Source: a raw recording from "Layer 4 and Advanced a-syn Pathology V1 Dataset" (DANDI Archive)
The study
Alpha-synuclein preformed fibrils, which seed Lewy-like aggregates, were injected into mouse primary visual cortex (V1). Neuronal calcium was then imaged in vivo, in layer 4 at 3-6 months and, in another mouse line, at an advanced stage of pathology.

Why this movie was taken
It is one of many recordings collected to follow V1 activity, and was not chosen for what it shows. Live Scnn1a-Cre:GCaMP8s mouse 1965, 4 months after injection; the file does not say whether it received fibrils or was a control. The run is labelled DG, read as drifting gratings; stimulus times are not stored. Two-photon GCaMP8s, mainly in layer 4 excitatory neurons, brightens when they fire and does not label aggregates. Left: fluorescence, fixed contrast. Right: the same field as dF/F above each pixel's 30th percentile in this clip, 0% (black) to +81% (white); fine speckle is noise, embossed edges are tissue motion. Excerpt of raw frames 679-1278 of 1500, taken at 10 Hz; 4 averaged per frame, so 0.4 s per frame, 0-59.6 s. Rigidly aligned, smoothed, downsized; brief events are blurred. Bleaching not corrected. Spatial scale not recorded; view may be rotated or mirrored.

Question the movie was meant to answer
Which labelled cells, if any, change in calcium during the visual stimulation run, when, and are the changes shared or separate?

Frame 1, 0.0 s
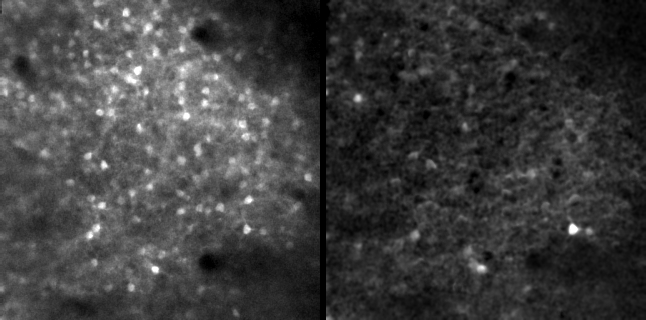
This is layer 4 of mouse primary visual cortex, the main cortical target of visual input relayed by the thalamus. Dozens of excitatory cell bodies expressing GCaMP8s sit in a haze of labelled dendrites and axons, and the round dark gaps among them are probably blood vessels, which carry no sensor. When a neuron spikes, calcium enters through voltage-gated channels and binds the sensor, which brightens; pumps and buffers then bring calcium back down. In healthy V1, a drifting grating typically drives the subset of cells tuned to its orientation and direction, while recurrent input and arousal can lift many together. The recording asks which cells respond and whether they do so jointly. Fibril-seeded synuclein could alter this, but this mouse's treatment is unknown and aggregates are unlabelled.

At this moment activity is sparse. One neuron low in the field, away from the densest cluster, is far above its own baseline, with a weaker neighbour beside it; another low cell and one near the opposite edge are also raised. Most somata that look bright in raw fluorescence show little dF/F, so their brightness probably reflects sensor level or resting calcium rather than current firing. The faint crescents on some cells fit slight tissue movement. With no stimulus times, I cannot say whether a grating evoked these signals.

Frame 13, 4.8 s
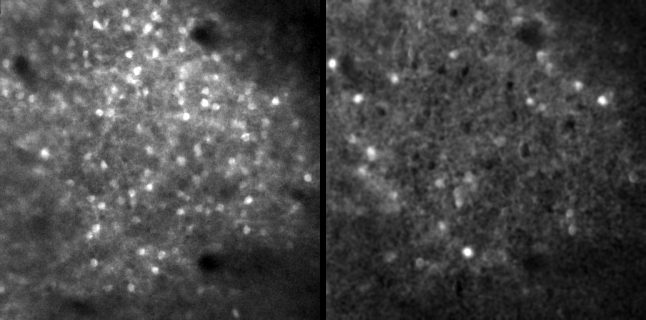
Layer 4 neurons switch on in a staggered sequence while a shared signal climbs behind them. The neuron that led at the start loses about half its signal within 0.8 s, as expected when spiking slows and calcium is cleared, then brightens again at 2.8 s, so it fired in at least two bouts. Another low cell switches on at 0.4 s and stays near the display ceiling to 4.8 s. GCaMP8s signals from brief spiking usually fade in well under a second or so, so this cell probably kept firing.

From 2.0 s a small group near one edge rises: one soma jumps from near baseline to the ceiling by 2.4 s, and a neighbour that had been fading brightens again with it. A cell on the opposite side climbs from 3.2 s and is at the ceiling by 4.0 s, with weaker cells nearby. This turnover could reflect a change of grating, with differently tuned cells recruited, but spontaneous or arousal-linked firing is equally possible.

The neuropil haze grows from about 1.6 s, peaks at 2.8 s, dips at 3.6 s and recovers by 4.8 s. Several cells therefore join as the summed activity of dendrites and axons rises, yet each keeps its own time course.

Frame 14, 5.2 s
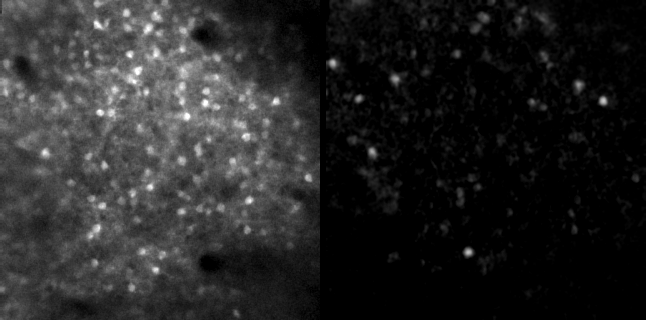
The shared component of the signal drops away across layer 4 within 0.4 s, while several individual neurons stay active. Between 4.8 and 5.2 s the field loses about a fifth of its brightness, the diffuse neuropil haze falls close to baseline nearly everywhere, and many weakly raised somata fade with it, so part of their apparent activity was probably the surrounding haze. The likeliest biological cause is a fall in the summed activity of many dendrites and axons, as thalamic or recurrent drive, or arousal, ebbs. Dimmer illumination would reduce the contrast between cells and their surroundings in the same proportion, but that contrast falls only about half as much, and the same resting cells stay visible, so neither illumination nor a large focus shift explains the drop well.

The low cell and the brightest cells near both edges remain above baseline though dimmer. Two neighbours on the opposite side lose little more than the haze around them lost, so their own calcium has hardly changed. These cells are therefore probably still firing or only starting to clear calcium from their own spikes. A faint local haze also persists beside the edge group.

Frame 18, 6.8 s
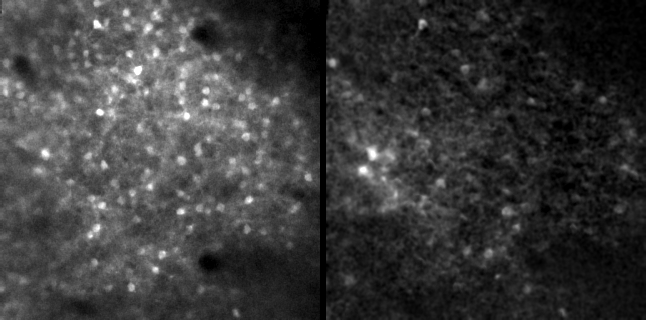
Layer 4 passes from a lull into a new rise that is part shared, part local. By 6.0 s the neuropil haze is at baseline and only a few somata stay faintly raised. The low cell fades over about a second, while the opposite-edge cell drops by more than half between 5.2 and 5.6 s, so the first probably tapered its firing and the second stopped more abruptly as calcium was cleared.

At 6.4 s the haze returns, strongest around the edge group, and by 6.8 s two adjacent somata there far exceed everything else. One never quite lost its earlier signal; the other is newly recruited. Nearby processes brighten with them, suggesting that shared input or local recurrent excitation drove this cluster. One low cell also rises at 6.4 s, then weakens.

The weaker rise spans most of the tissue, as arousal or a visual stimulus could produce. Slight embossing at 6.8 s marks a small sideways shift of the tissue, which cannot produce so compact a cluster, already rising at 6.4 s.

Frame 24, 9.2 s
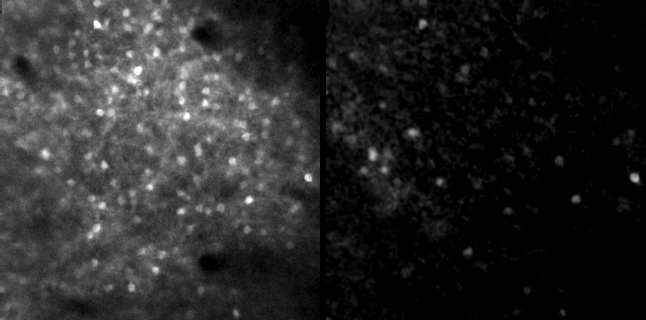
The shared rise in layer 4 peaks and then ebbs, while individual neurons keep switching on and off at their own times. The neuropil haze stays high until about 7.6 s, then sinks over more than a second. It goes first on the side opposite the edge group and lingers around that group, so summed dendritic and axonal activity probably ends unevenly; uniform dimming cannot explain this pattern, though a tilt or focus shift could contribute.

Within the edge group, one soma stays high to 8.4 s, its original partner fades after 7.6 s, and a third neighbour climbs past both by 8.4 s. All three have fallen to roughly half of their peaks by 9.2 s. These adjacent cells therefore share a period of activity and its ending, but peak at different moments within it.

Across the field, two neurons brighten by 7.6 s: one fades quickly, while the other peaks near 8.0 s and decays slowly. Another cell at that far edge rises at 8.8–9.2 s as the haze falls, so its signal is not neuropil contamination. Changing visual drive to differently tuned cells could cause this, but so could spontaneous firing.

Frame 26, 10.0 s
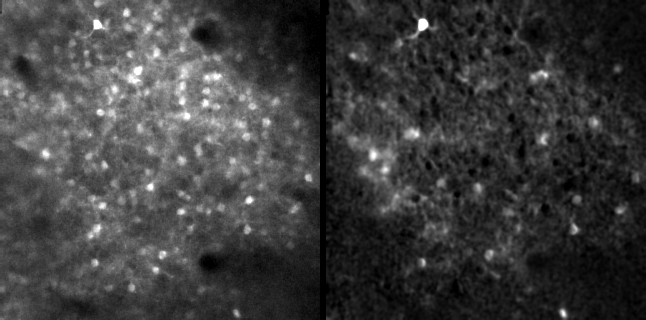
Layer 4 enters another shared rise, with one neuron near the upper edge firing far more strongly than the rest. Its soma was only modestly raised at 9.2 s, then jumps to the display ceiling by 9.6 s and stays there at 10.0 s, and its proximal processes light up too. This fits a sustained burst, with back-propagating spikes opening calcium channels in the dendrites; the process brightens in step with the soma, so tissue movement alone does not explain it.

The neuropil haze returns across most of the field over the same 0.8 s, strongest around the edge group, whose somata brighten again. A pair across the field and several low cells join by 10.0 s, so rising input to the network recruits only some cells. Many round spots look dark within the haze. Some are probably somata that are not firing, but about half of them come from a slight sideways shift of the tissue.

The far-edge cell that peaked at 9.2 s fades as the haze rises, so its timing is separate. A new stimulus or arousal could drive this shift.

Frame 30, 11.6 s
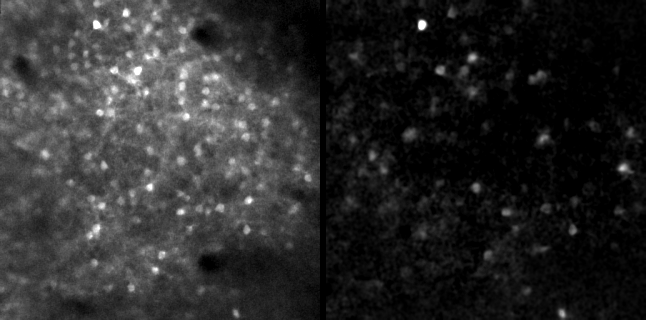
Layer 4 hands activity from one local group to another as the shared rise ends. The edge group and its haze hold through 10.8 s, then fade over 0.8 s, as expected when firing stops and calcium is cleared. Four neighbouring neurons between the upper-edge neuron and the centre emerge faintly at 10.8 s, stand out at 11.2 s and partly persist at 11.6 s, when the neuropil haze is nearly gone. A far-edge cell also rises over this period. These signals outlast the haze, so they are probably the cells' own firing. Their joint onset suggests common input or mutual excitation, perhaps from a new grating.

The upper-edge neuron stays at the display ceiling, so it probably kept firing, though saturation hides any partial decay. The signal in its processes weakens from 10.0 s and is nearly gone by 11.2–11.6 s while the soma remains bright. Thin dendrites clear calcium faster than the soma in general, so this fits firing that has begun to slow. Many of the sharp dark spots vanish between 10.4 and 10.8 s because the tissue shifted sideways, so their loss says little about the neurons.

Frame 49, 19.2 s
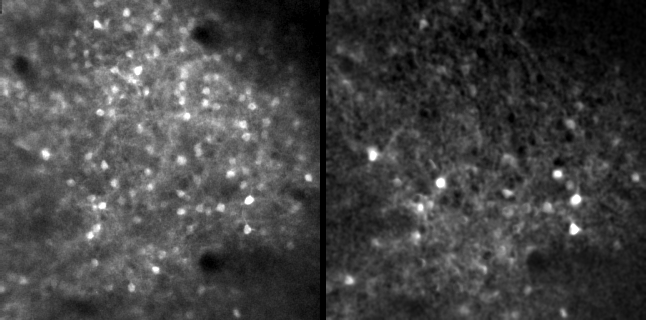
Layer 4 falls nearly silent, then rebuilds as single neurons switch on with successive weak returns of the shared signal. The upper-edge neuron is still at ceiling at 12.8 s and fades over about three seconds, probably as firing tapers. A cell inward of it, active at 10.0–10.8 s, returns at 12.4–12.8 s with moderate haze. By 14.0 s most of the field is near baseline, probably a network lull.

A neuron right of centre jumps to the ceiling at 14.8 s, just as haze reappears, shows faint processes leaving its soma, and is weak by 16.8 s. A far-edge cell starts at 16.4 s with another brief haze and dominates. Of two adjacent neurons, one fades as its neighbour reaches the ceiling by 17.6–18.0 s and stays high, and a third cell left of centre reaches the ceiling with it. A lower cell, active at 14.8 s, drops out and returns at 17.6 s, so it fired in separate bouts. These signals stand far above the haze and persist at 18.4 s, when it is nearly gone, so they are the cells' own.

At 19.2 s haze surges, strongest in the lower half, as two more low neurons reach the ceiling. Strong shared rises have now come near 6.8–7.6, 10.8, 14.8 and 19.2 s, roughly every four seconds, as a repeated grating would produce, although smaller rises fall between them and stimulus times are unknown.

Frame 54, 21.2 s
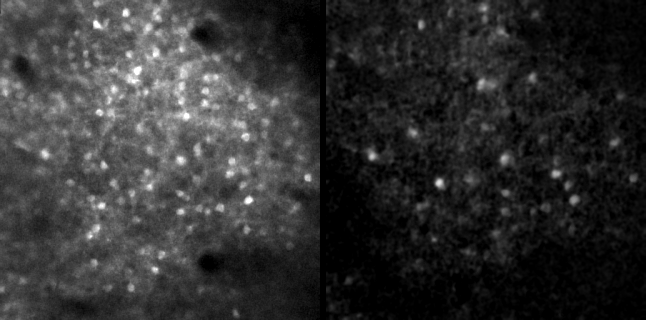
The low neurons of layer 4 wind down and firing moves toward the centre and upper part of the field, each cell on its own schedule. The two low neurons that reached the ceiling at 19.2 s decline from 19.6 s. One is almost gone by 21.2 s while the other dips and is moderately raised again, so their shared onset did not mean equally long firing. The neighbour that took over near 18.0 s holds near the ceiling to 20.0 s, then loses about a third by 21.2 s. The ceiling-bright cell left of centre stays strong longer and dims only at the end. Both probably spiked repeatedly for more than three seconds.

Three central neurons in a loose column strengthen at 19.6 s, just as the haze weakens, so their signals are probably their own. The lower two then fade while the upper one persists. A close pair higher up emerges by 20.4 s and outlasts the others' decline.

The haze falls to 20.4 s, returns almost to its 19.2 s level at 20.8 s, then sinks, most completely in the lower field, fitting uneven neuropil activity. A grating change could cause this handover, but so could spontaneous firing.

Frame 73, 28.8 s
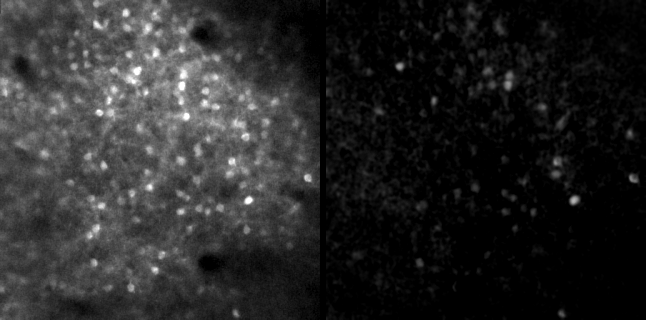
Layer 4 runs through two population swings, nearly falling silent between them, and different neurons dominate each. From a low at 22.0 s, haze and somata recover by 23.6–24.0 s. The close upper pair strengthens, two neurons above it join, and cells on both sides of the centre brighten; one lower-central neuron reaches the ceiling at 24.0 s and fades within a second. Most others have faded by 24.8 s, when a neighbouring cell stands out, and by 26.4 s little remains. The neuron that took over near 18.0 s had fallen to a weak signal by 22.0 s, after about four seconds. The cell left of centre dips at 22.0 s, recovers with the haze and is lost after 24.4 s, so its activity spanned about seven seconds in two bouts.

At 27.6 s haze returns across the field, and a low neuron, moderately active at 21.2 s and later quiet, reaches the ceiling while another low cell also fires strongly. Dark spots and embossing come largely from a sideways tissue shift, which cannot create these strong signals. At 28.0 s an upper-central pair flares as the haze ebbs, then fades by 28.8 s with a column of neighbours still faintly visible. The low neuron is down to about half its ceiling signal. Haze peaks near 24.0 and 27.6 s keep the spacing of about four seconds, so a repeated grating is a plausible driver.

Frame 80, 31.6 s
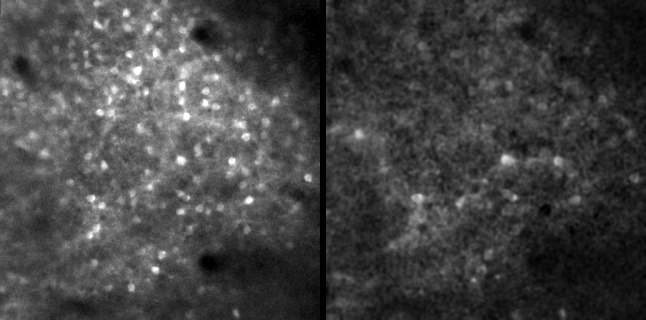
Layer 4 falls into its deepest lull so far, then rebuilds more gradually than before. By 29.6 s the haze is at baseline and only the low neuron that reached the ceiling at 27.6 s clearly stands out. It dims over several seconds, probably as firing tapers. The upper-central column noted at 28.8 s fades too, which argues against a lasting focus change as its cause.

Recovery starts at 30.4 s with two adjacent lower-central somata, before much haze. At 30.8 s a diffuse patch rises first on the side opposite the low neuron, then spreads, and by 31.6 s haze covers most of the field. The vessels stay darker, so dendrites and axons are its likely source, though refocusing may add texture. A central neuron and a cell beside it strengthen from 31.2 s. A low cell shows a ring, as expected of sensor excluded from the nucleus, then brightens with nearby processes. An upper neuron has faded meanwhile, so shared drive, perhaps arousal or a grating, recruits only some cells.

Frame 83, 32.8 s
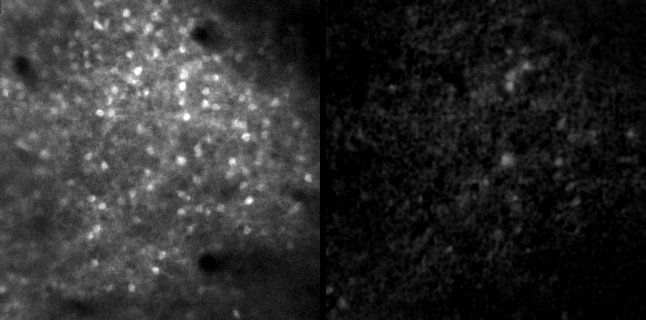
The shared rise in layer 4 peaks at 32.0 s and collapses within 0.8 s, leaving only a few neurons with signals of their own. Haze first strengthens across most of the field while the upper and low vessels stay darker, again pointing to labelled dendrites and axons. Its fall to near baseline by 32.8 s is fast enough for GCaMP8s clearing after summed drive stops, though a focus or illumination change could sharpen it.

Somata part ways during this collapse. A compact low pair stays bright at 32.0 s, then nearly vanishes by 32.8 s, and a cell near one edge dissolves into broader haze before fading, so both probably stopped firing as the drive ended. The central neuron dims but outlasts them. An upper-central cell, faint from 32.0 s, holds on and a neighbour joins it at 32.8 s against falling haze, so their signal is probably local firing. This repeats the earlier pattern of shared onset and separate endings, and a grating change remains only one possible cause.

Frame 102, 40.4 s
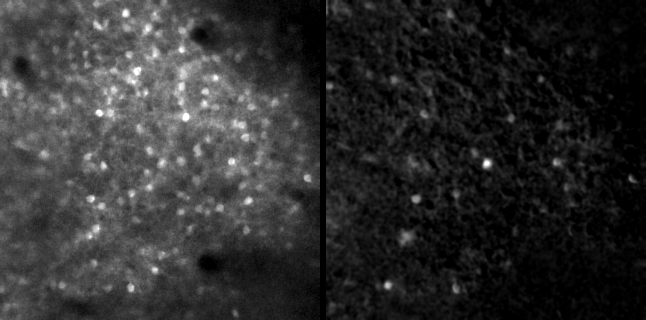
Layer 4 builds into another shared rise, then falls into a lull about as deep as the one near 30.0 s, with different neurons dominating on each side. The haze first drops to baseline at 33.2 s and returns by 34.0 s while the central neuron fades to a faint ring. By 35.2 s haze is strong and a neuron above the low vessel is bright. At 35.6 s another neuron toward the edge group reaches the ceiling and a cell near the lower border fires with it. By 36.8 s these have weakened and a lower-central cell takes over, so the firing is handed on within the shared period.

By 38.0 s the haze is below baseline almost everywhere, yet scattered somata, including that lower-central cell, remain raised; they fade by 39.2 s, consistent with tapering firing and calcium clearance. The resting cells keep their appearance and most of their contrast as the haze goes, so reduced network drive explains the lull better than dimmer illumination or a lost focal plane.

At 40.0 s, when haze partly returns, a different central neuron is near the ceiling and several lower cells join, and the central one holds at 40.4 s as the haze ebbs. Embossing shows movement, but cannot easily explain such compact signals. A grating or spontaneous drive could recruit them.

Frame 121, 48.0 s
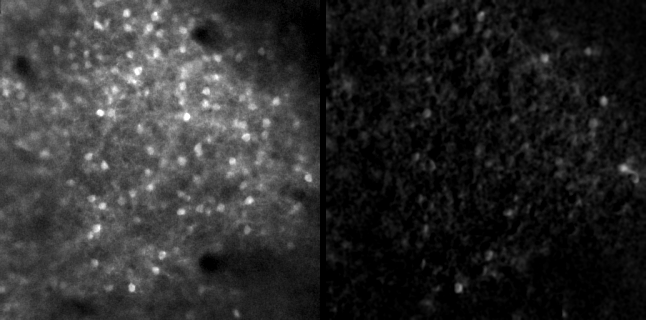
Layer 4 keeps a small set of neurons active through two drops in the shared signal, and activity later moves toward one side of the field. The haze falls below baseline at 41.2–42.0 s and again at 45.2–45.6 s, about four seconds apart. Within the first drop the central neuron, the one above it and another beside it stay raised, and the central one brightens again from 42.4 s. It declines from 44.0 s and is faint by 46.4 s, so it probably fired repeatedly over about five seconds in two bouts. A low neuron is at baseline at 41.6 s, reaches the ceiling by 42.8 s, then declines, as expected of a separate bout followed by calcium clearance.

Between the drops, patchy haze returns and cells toward one edge join by 44.0 s. From 47.6 s a new compact signal appears beside an edge cell, perhaps a soma or process; by 48.0 s that edge cell is itself beginning to rise.

Both drops come about four seconds apart, as the earlier shared swings tended to, which suits an externally paced input such as a repeated grating better than accidental focus changes. Contrast falls nearly as much as brightness in these two drops, so movement may still deepen them. A grating change could explain the turnover, but so could spontaneous firing.

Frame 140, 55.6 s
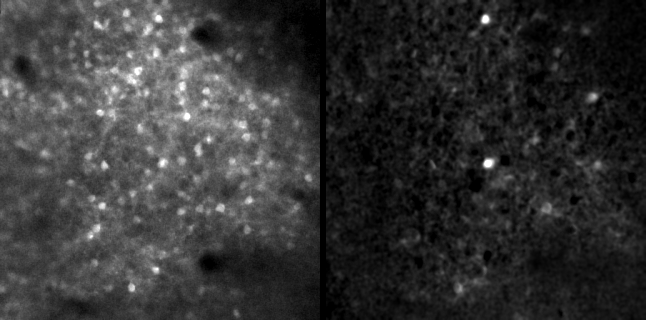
Layer 4 passes firing between small groups of neurons as the shared signal falls, recovers and falls again. By 48.8 s the edge cell reaches the ceiling and a neuron further inward stands out; the edge cell stays there at 49.2 s, when the haze is gone, so its signal is its own. Both have largely faded by 50.4 s, after a low cell on the opposite side reaches the ceiling at 50.0 s, and a central neuron rises.

At 51.2 s haze peaks and the neuron above the low vessel fires briefly. Two neighbouring lower neurons dominate at 52.0 s amid haze strongest around and below them, then decay over about two seconds, suggesting shared drive followed by clearance. The central neuron that led at 40.0 s switches on again at 52.4 s, persists through the dark field at 54.4 s and reaches the ceiling by 55.2 s, so it probably kept firing; an upper neuron is recruited with it at 55.2–55.6 s, before most of the haze.

Haze returns with sharp dark spots at 55.6 s; silent or less active somata could leave them below baseline, with some added by tissue movement. A grating change remains only one possible cause.

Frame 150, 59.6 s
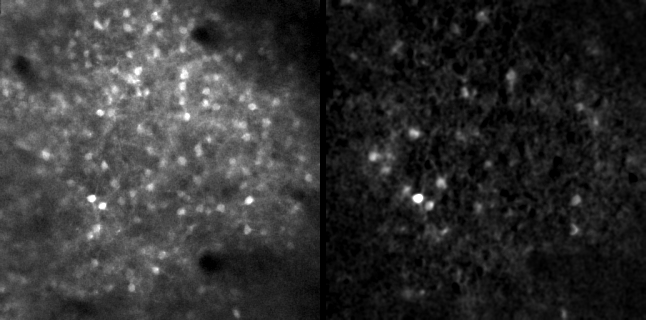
Layer 4 hands its firing from the central and upper neurons to a new local cluster, which starts during a low in the shared signal. Haze falls close to baseline by 56.4 s, yet both earlier neurons stay bright. The upper one is down by about half by 57.6 s, while the central one fades over about three seconds, too slow for GCaMP8s clearance alone and therefore probably tapering firing. Another neuron flares at 57.6 s and soon fades.

At 58.4 s a lower neuron nears the ceiling while the haze is still low, so its signal is its own. Haze surges at 58.8 s and recruits scattered cells, including one across the field. By 59.6 s the haze has ebbed, but several of the lower neuron's neighbours and a small group nearer the edge stand out. This suggests common input or local recurrent excitation, though movement may contribute.

Over the minute, neurons mostly kept separate schedules over shared swings that recurred about every four seconds. Such regular pacing suggests repeated visual stimulation, but without stimulus times neither grating tuning nor any synuclein effect can be inferred.

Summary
Excitatory neurons in V1 layer 4 receive thalamic and recurrent input. Spiking admits calcium, which brightens GCaMP8s, and clearance dims it. Over the minute, small and changing sets of neurons were active on top of a fluctuating neuropil signal, probably from labelled dendrites and axons. That shared signal swung about every 4.0 s, a period carrying a quarter of its fluctuation. One low neuron led at 0 s. A cluster near one edge dominated from about 6.8 to 8.4 s, and a strong upper-edge neuron from 9.6 to 12.8 s. After a lull at 14.0 s, firing resumed in staggered order. A cell left of centre stayed active from about 17 to 24 s with a dip at 22.0 s. Shared rises peaked near 24.0, 27.6, 32.0 and 35.2 s, with lulls between. A central neuron was raised from 39.6 to about 45 s and again from 52.4 s, and two lower neurons dominated at 52.0 s. A new lower cluster started at 58.4 s and was still active at the end. Dimmer illumination does not explain most lulls, because contrast falls only about half as much as brightness; embossing comes largely from small sideways shifts.

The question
The movie answers this well for when and how jointly, but not for why. Many, but not all, labelled cells change. The haze is widely shared (typical correlation between places 0.84), whereas somata measured above their local haze are typically uncorrelated (about 0). Frames at 9.2, 21.2 and 59.6 s show compact somata well above a weak background. Somatic onsets nonetheless gather in the rising part of the 4 s swing, so cells tend to join a shared drive but differ in which swing they join and how long they last. Without stimulus times or treatment, the movie cannot show which changes gratings evoked, or any synuclein effect.

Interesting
1. The 4.0 s rhythm is probably paced by the stimulus. Another 4-month grating run of this mouse shows the same period, peaking at the same moment, about 3.7 s after each multiple of 4 s from run start; a spontaneous run in another mouse shows no such rhythm. It is weak or uncertain in the other grating runs checked, and proportionally stronger in the lower field here. Neuropil in V1 layer 2/3 responds to gratings more reliably than nearby somata (PMC5519560), which fits. Confidence is moderate to high for the rhythm, moderate for its cause. Stimulus logs would test it.

2. Some distant neurons return together. An edge-group soma, a neuron inward of it, one nearer the centre and one across the field are all raised at about 7.6–11.6, 19.2–21.6 and 59.2–59.6 s, more often than shifting their traces in time would predict, even by whole 4 s cycles. They could share tuning or form a recurrent ensemble. The group was picked by eye from these frames, so the full run should test it independently.

3. Some neurons stay raised for about four to seven seconds, across a shared lull (from about 17, 39.6 and 52.4 s, the last two the same central cell), longer than GCaMP8s clearance alone. This probably means repeated firing, from successive stimuli, persistent drive or abnormal excitability. Spike inference at the full rate, or targeted electrophysiology, and comparison with controls would test this.

